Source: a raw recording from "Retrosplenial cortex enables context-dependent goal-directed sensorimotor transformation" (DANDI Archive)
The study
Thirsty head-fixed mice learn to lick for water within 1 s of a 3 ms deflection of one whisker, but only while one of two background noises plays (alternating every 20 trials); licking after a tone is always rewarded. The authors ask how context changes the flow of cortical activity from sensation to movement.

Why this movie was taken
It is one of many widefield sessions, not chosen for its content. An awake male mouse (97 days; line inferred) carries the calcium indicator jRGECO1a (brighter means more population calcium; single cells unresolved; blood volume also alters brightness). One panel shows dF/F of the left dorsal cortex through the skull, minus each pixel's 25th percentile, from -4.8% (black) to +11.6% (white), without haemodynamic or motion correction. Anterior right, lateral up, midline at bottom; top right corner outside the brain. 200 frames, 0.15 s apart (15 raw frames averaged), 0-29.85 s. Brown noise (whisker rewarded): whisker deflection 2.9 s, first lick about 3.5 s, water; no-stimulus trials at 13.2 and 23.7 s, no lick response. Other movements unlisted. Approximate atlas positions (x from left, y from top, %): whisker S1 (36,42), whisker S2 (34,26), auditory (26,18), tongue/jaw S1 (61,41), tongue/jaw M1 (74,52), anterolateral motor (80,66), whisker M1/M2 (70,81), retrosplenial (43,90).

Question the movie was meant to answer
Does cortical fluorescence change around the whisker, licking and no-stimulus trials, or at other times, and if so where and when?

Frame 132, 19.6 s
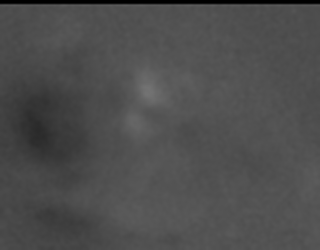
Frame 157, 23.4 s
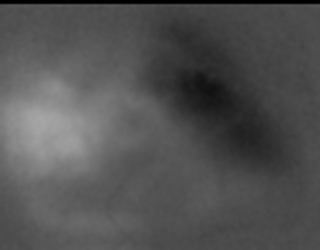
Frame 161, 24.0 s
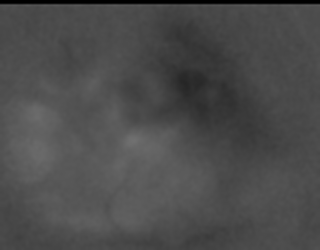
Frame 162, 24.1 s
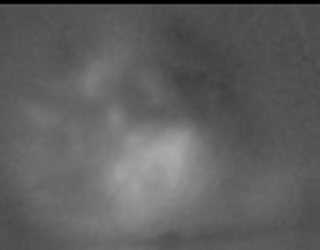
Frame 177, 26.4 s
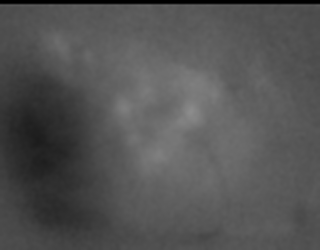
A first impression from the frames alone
The touch-site pair lights up with a limb burst in a trial without a whisker deflection. Seen: at 24.1 s, about 0.4 s into the no-stimulus trial, limb cortex jumps to about 5-6% in one frame, and spots at the whisker S1 and S2 touch sites reach about 3%, close to their touch-trial size. No lick response followed. After touch, S1-S2 led limb by one frame; here they rise together. Inference: self-generated whisking or whisker contact during body movement may excite the same columns, or an internal event may reactivate the touch pattern. Either would matter for any decoder that treats S1-S2 activity as evidence of touch, and a touch-like event without a lick bears on how sensation becomes action.

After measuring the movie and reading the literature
Whisker column lights during limb burst, no touch
In one trial with no whisker touch, the cortical spot for the trained whisker lit up together with limb cortex, but the second spot that marks a real touch formed no peak of its own, so this is not the touch pair; whether movement or coincidence lit the first spot is untested.

The decisive test, whisker and body video, could not be run, and the pixel test for a general S1-limb link came out weak. What follows is one event in one mouse.

When a magnet flicks whisker C2, the first frame shows a focus in S1 and one in S2; limb cortex then brightens. The first reader saw the same pair in a trial without a flick. Half of that holds. At 24.15-24.3 s limb cortex rises from -0.9 to 7.1%, and an S1 focus appears two pixels from where 4 of 4 deflections land, with nearly touch contrast (1.3 against 1.4). The tdTomato movie shows no such step.

The S2 half does not hold. The touch focus lies near (115,74); this spot peaks near (91,79), 0.7 mm away, and the signal falls smoothly towards the touch site. A spot at that place also follows real touches, one or two frames late, with the limb burst. Over the local S2 field the event correlates 0.88 with that later phase and 0.11 with touch onset. Against this reading, the S2 touch site still stepped by 0.40, not far below the weakest touch (0.54), and regression leaves a touch weight of 0.59 inside S2. A weak hidden touch component remains possible.

Lateral S2 genuinely accompanies limb bursts in this mouse: 8 of 18 away from touch, 2.4 expected, mostly in one clip. The C2 column does not clearly do so: 8 of 18 against 5.7 expected, 2 of 8 in the other session, and 24 of 36 non-touch S1 events have no limb rise. All three came together in 7 of 18 bursts, 6 of them in this movie and outside listed trials except this one. The link with the trial is probably accidental.

A spontaneous twitch with whisker movement is the best inference, at about one half. Twitches accompany whisking, whisking-related S1 activity depends on thalamic input, and C2 carries a metal particle. Coincidence of two common events is a serious rival. Internal replay is less likely, though S1 and S2 touch sites covary without deflection in 5 of 5 calcium movies.

Fifteen-frame averaging hides any S1-limb order under 0.15 s but cannot make a focus at a fixed site.

The passages read in the source do not report this. Spontaneous C2-like and limb-like motifs are known (PMC7026117). What is left is a hint: only 3 of 36 non-touch S1 events reach touch level in S2, so a decoder should require both sites.

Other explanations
(1) Coincidence of a common spontaneous S1-column event with a limb burst, about 0.3. For: the S1-limb counts above; S1 focus lights often (36 non-touch events in two clips). Against: this is the largest S1 step in its movie outside touch (1.02), in the same frame as the largest limb rise outside touch (5.3).
(2) Internal reactivation of the touch pattern, about 0.13. For: exact S1 focus; S1 and S2 touch sites covary without deflection in 5 of 5 calcium movies (r 0.24-0.64; above the 95th percentile of same-distance pairs in 4 of 5); touch regression weight 0.57. Against: no S2 peak at the touch site; weight 0.09 outside the S1 disc; lateral S2 and limb dominate.
(3) Actual deflection, contact or mislabelled trial, about 0.05: about 0.2 s too late, no S2 touch peak; no video.
(4) Blood volume, motion, display, about 0.02: one-frame column-sized rise, quiet corner, 0 of 1 tdTomato movie. Projection and averaging: single panel, no projection; 15-frame averaging (0.15 s) hides S1-before-limb order below 0.15 s, so 'together' means within a frame, but cannot create a focus at a fixed site. 25th-percentile subtraction shifts levels, not steps. The recovering frontal dark trough affects raw levels. The 30 s excerpt prevents any estimate of session-wide rate.

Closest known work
Nearest: PMC7026117 (opened, passages): VSD template matching finds spontaneous forelimb, hindlimb and C2-whisker motifs resembling evoked responses, under anaesthesia and in quiet wakefulness. Same: evoked-like patterns without stimulus. Different, and all that is left as new: in one task trial the C2 column in S1 lit with limb cortex and lateral S2, without a peak at the S2 touch site.
PMC13326863 (opened, passages): brief spontaneous whisking coincides with whole-body twitches; auditory cortex, two-photon.
PMC10860602 (opened, passages): whisking-related wS1 activity depends on thalamic input; electrophysiology, no limb or S2 map.
PMC13313688 (source, opened): baseline wS1-wS2 correlation; no such event found.
PMC8788860, PMC8285666 (abstracts only): whisker-detection tasks.

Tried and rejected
Whole-map touch template: three deflections agree only at r 0.40-0.48, and other non-touch frames match it better than this event (main 197 r 0.46, 188 r 0.33; other session frame 9 r 0.59; event 0.14-0.26). Regression was unstable: touch weight -0.02 with a post-touch template that includes S1 carry-over, 0.57 without it. S1 site as a special hot spot: top 0.2% by focal peaks, but only 59th-68th percentile by step amplitude, so dropped. S1-limb coupling as a general rule: not supported. The proposed shuffle test does not refute spontaneous S1-S2 pairing, but this event is not a clear example. Touch sites in other mice were placed by eye from single deflections; thresholds were chosen after seeing the event; neighbouring frames are not independent.

